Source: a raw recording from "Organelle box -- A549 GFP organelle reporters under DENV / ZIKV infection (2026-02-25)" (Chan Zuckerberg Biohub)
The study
Live A549 human lung adenocarcinoma cells, each well carrying one of five GFP-tagged organelle markers, were imaged in 3D every 6 h on a spinning-disk confocal in two uninfected wells, a Dengue-virus well and a Zika-virus well.

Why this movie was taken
It is one of 9 fields from Zika well D5 with the GOLGA2 marker, in a collection made to follow organelles and cell shape with and without virus; it was not chosen for any event. Left: GFP-GOLGA2 (Golgi marker), maximum projection that may not span the full cell depth, gamma 0.7, fixed contrast, brightest parts may saturate. Right: label-free phase reconstructed from brightfield, one plane. Only a minority of cells on this plate appear to carry the tag, and no channel shows which cells are infected. There are 4 frames, at 0, 6, 12 and 18 h after the first; filming began a few hours after virus was added, exact delay and dose not given. Scale 0.352 µm per pixel. Cells can move, divide or detach unseen between frames; bleaching, drift and focus are uncorrected. Fields of one well may overlap and are not independent replicates.

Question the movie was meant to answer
In the Zika-virus well, do the GFP-GOLGA2 signal and the cells' shape, number or attachment change over 18 h, and if so, how and in which cells?

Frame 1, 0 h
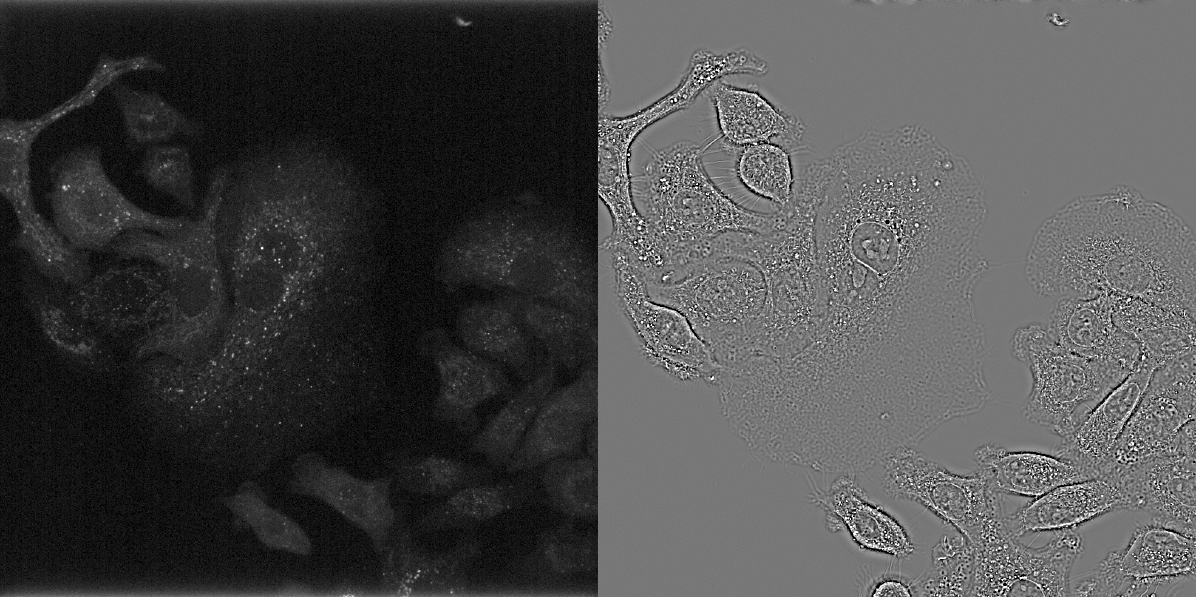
These A549 lung epithelial cells are attached and mostly spread in subconfluent islands, and none shows a compact GOLGA2-labelled Golgi, so this field probably holds few or no tagged cells at the start. GOLGA2 (GM130) is a cis-Golgi matrix protein that helps tether vesicles arriving from the ER and link stacks into a ribbon beside the nucleus. Zika virus replicates on ER membranes, and its new particles mature through the Golgi, so infection could disturb this organelle or eventually kill the cell. The experiment follows both possibilities.

At this point, a few hours after virus addition, most cells show only weak diffuse signal and scattered puncta. In the uninfected wells of this experiment, tagged cells carry a very bright compact body beside the nucleus, while their untagged neighbours show this same weak haze, puncta and faint perinuclear rings. A giant, very flat cell has the most puncta, clustered around its nuclear region and trailing into the cytoplasm, where phase also shows many granules. Autofluorescent lysosomes or similar granules are therefore likelier than dispersed Golgi, although very weak tagging cannot be excluded. The giant cell appears to have two adjoining nuclei, which suggests polyploidy; similar giant cells with two nuclei occur in the uninfected wells.

Its neighbours range from broad to spindle-shaped, and one small cell is anchored by fine retraction fibres, suggesting it recently pulled in its edge. A rounded cell at the field edge could be dividing or loosening. Nothing here identifies infected cells, so this scattered pattern is the baseline, not evidence of viral Golgi fragmentation.

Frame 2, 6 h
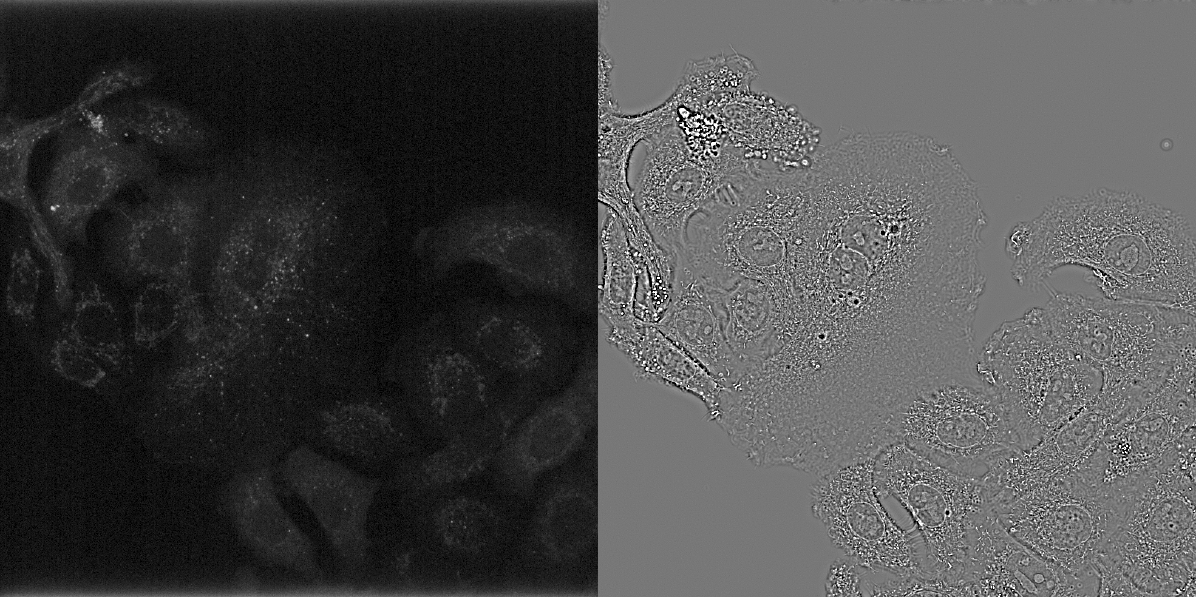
Most cells kept spreading and rearranging over these 6 h, with no sign of widespread detachment. In the lower island, formerly spindle-shaped cells now lie broad and flat and have closed gaps, while the large fan-shaped cell above them has opened an arched free edge. Left of the giant cell, two small nucleated cells now sit where one larger cell was outlined. Both carry the same dim cytoplasm and thread-like perinuclear ring that the larger cell had, so they are possibly daughters of an unseen division.

The haze that filled many cells has weakened, leaving faint threads and dots hugging the nucleus in more of them. Flattening would thin the cytoplasm and make such structures easier to resolve. Untagged cells in uninfected wells show similar rings, so these are more likely autofluorescent organelles than a Golgi newly brought out or rearranged by infection. The giant cell keeps its puncta, but the brightest have lost about a third of their contrast; puncta also dim over these hours in most of the uninfected fields compared, so this points to bleaching, focus or spreading rather than to the virus. Its two nuclei lie pressed together.

The clearest possible injury is in the upper-left island, where a cell has a beaded margin beside a bright clump of refractile granules. One of the two small cells there may have died, but migration could also explain its disappearance, and infection remains unproven.

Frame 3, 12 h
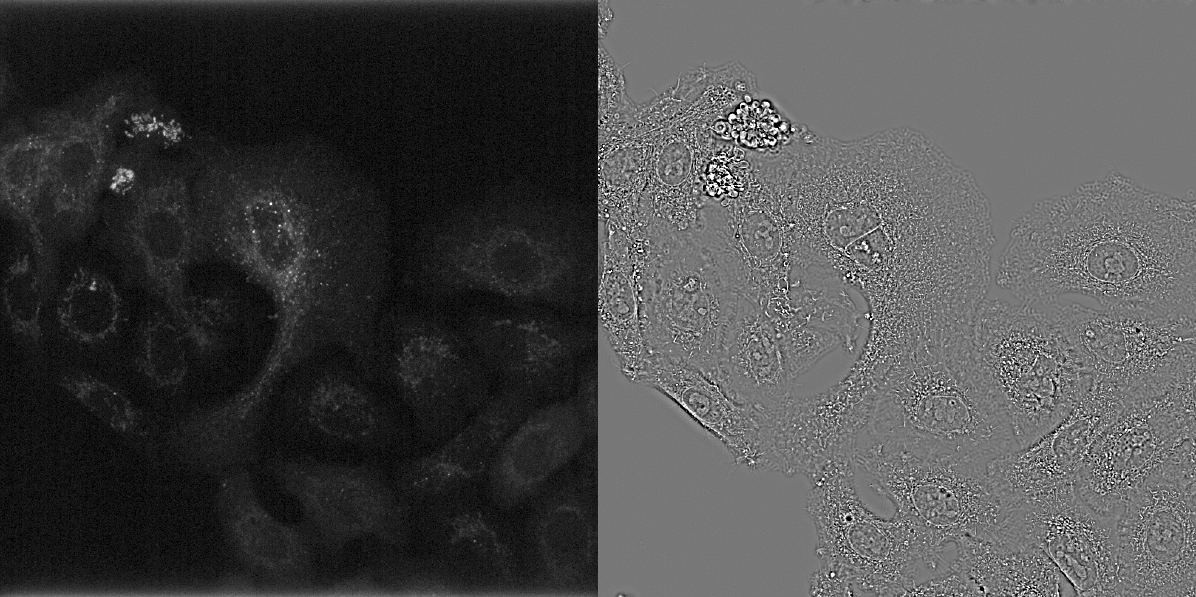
At least one cell in the upper-left island has probably died by apoptosis. Where the beaded-margin cell lay, there is now a compact cluster of refractile, bleb-like bodies, with a second cluster beside it that may be the earlier granular clump, displaced. This strengthens the injury reading at 6 h. Both clusters are bright in the GOLGA2 channel, but condensed dying cells often autofluoresce, so this is not evidence of more Golgi protein. Zika could be the cause, though uninfected cultures also lose cells.

The giant cell survives but has withdrawn its lower-left territory, leaving a smooth concave edge of the kind contractile actin bundles produce between adhesions. A neighbour's thin lamella already occupies much of the vacated ground, leaving a small open gap. The giant cell's puncta now ring the nuclear region and line that edge, as expected if organelles are carried with the retracting cytoplasm. They have also brightened to about their 0 h level. Simple bleaching cannot explain a recovery, so gathering of cytoplasm or a focus change probably contributes.

Elsewhere the cells remain attached and motile: the fan-shaped cell has largely closed its arched edge, and one small cell has flattened widely, its perinuclear threads forming a near-complete ring with one brighter focus. That focus lies at a refractile inclusion in phase, which favours a lysosome or vacuole, and similar rings in untagged, uninfected cells argue against reading this as a Golgi.

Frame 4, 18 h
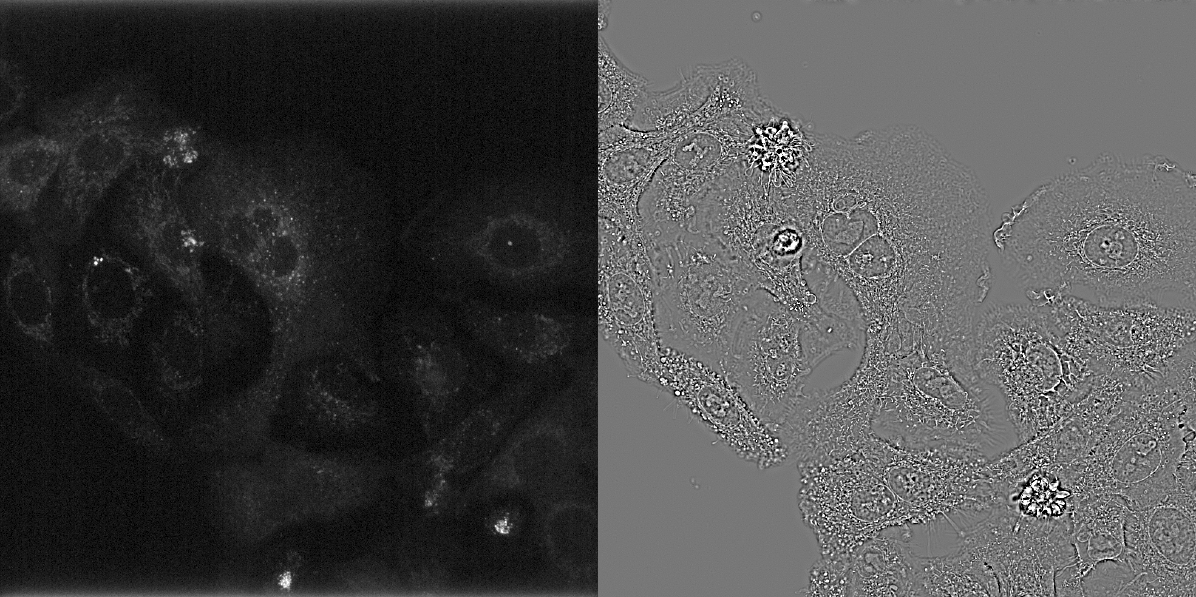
A cell with a convincing tagged Golgi is now present for the first time: in the lower-right island, a small angular, intact cell carries a saturating compact GOLGA2 body directly beside its nucleus, and a second such body lies at the lower field edge. Both resemble, in place and form, the smaller compact Golgi of tagged cells in uninfected wells. These cells probably crawled in unseen, and at least the first shows no obvious Golgi dispersal, though its infection state is unknown.

Next to it, a refractile, bleb-like cluster marks a second site of probable cell death. It is only modestly bright in the GOLGA2 channel, mainly along one side. In the upper-left island one earlier cluster persists, while the other has gone from its old position. A small rounded body, bright in the GOLGA2 channel, now overlies a neighbour's nuclear region; it could be the displaced remains or material being engulfed, which epithelial cells can do. Two foci of death do not establish Zika as the cause.

Most cells remain attached and motile. Two lower-island cells have closed the gap between them and drawn up their lower edge on retraction fibres, and both are crowded with refractile granules. The giant cell survives with several nucleus-shaped voids, strengthening the multinucleate reading, and its puncta have dimmed again. The fan-shaped cell has developed thick marginal ruffles, consistent with active actin remodelling.

In the ring-bearing cell, the ring is slightly wider, about 10 rather than 9 µm in radius, and its focus has become a few brighter dots beside refractile granules. Lysosomal autofluorescence is the likelier source, so viral Golgi fragmentation is not supported.

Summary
A549 cells adhere and crawl by remodelling actin and adhesions, while GOLGA2 helps tether vesicles and organise cis-Golgi membranes beside the nucleus. Zika virus replicates on ER membranes and matures through the Golgi, so infection could disturb that system. At 0 h the cells were attached in subconfluent islands, with weak diffuse signal and puncta but no compact Golgi, probably because few or none carried the tag. By 6 h spindle-shaped cells had flattened, the haze had weakened, and faint perinuclear threads and dots were visible in more cells. A cell in the upper-left island had a beaded margin beside refractile granules. By 12 h two bleb-like clusters lay there, making at least one apoptotic death probable, and the giant cell had withdrawn behind a smooth concave edge while a neighbour's lamella entered the gap. By 18 h another cluster had appeared in the lower-right island, beside an intact cell with a bright compact Golgi, and a second compact body lay at the lower field edge. Most cells remained attached and motile. The giant cell survived; its puncta dimmed at 6 h, recovered at 12 h and dimmed again at 18 h.

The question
Partly answered. Shape changes are clear: flattening from 0 to 6 h, giant-cell retraction and lamella spreading by 12 h, and ruffling at 18 h. Most cells stay attached, but probable deaths appear in the upper-left island (6–12 h) and the lower-right island (18 h). Crossing the field edge and unseen divisions prevent a reliable net count. No Golgi change can be shown. The faint rings, threads and puncta also occur in untagged cells of uninfected wells, and the one clearly intact cell with convincing tag, seen only at 18 h, has a compact Golgi. No refractile cluster of this size was found in four uninfected fields from two wells, and one was found in one other Zika field, at 18 h. That is suggestive, but too few fields and wells to assign the deaths to Zika. Other work gives mixed expectations: with a high dose, A549 layers begin to round at about 24 h after infection (PMC9431523), whereas with a low dose, wild-type A549 cells showed no loss of confluency after six days (PMC7349056). The dose and exact delay here are unknown, and no marker shows which cells are infected.

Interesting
1. The giant cell appears multinucleate, yet survives large retraction. Failed cytokinesis or cell fusion could produce it. I am fairly confident of multiple nuclei, but not of their origin; giant cells with two nuclei also occur in the uninfected wells, so virus is not required. DNA and membrane labels with frequent imaging would test this.

2. At 18 h a cell on the lower margin of the upper-left island, and two joined cells in the lower island, are crowded with refractile granules, somewhat like the beaded cell before the 12 h remains. This could be early injury or harmless vesicles and surface blebs. The marginal cell looked as coarse at 0 h, when it was thick, and survived, so confidence is low. Longer imaging with annexin V, a caspase reporter and later viral-antigen staining would show whether it predicts death and tracks infection.

3. The fan-shaped cell shows a single bright focus over its nuclear void at 18 h. It could be a lysosome or, less likely, a Golgi element lying above or below the nucleus, or an intranuclear body. The focus is clear, its identity is not. The original z-stack, lysosome dye and GOLGA2 antibody staining would separate these.

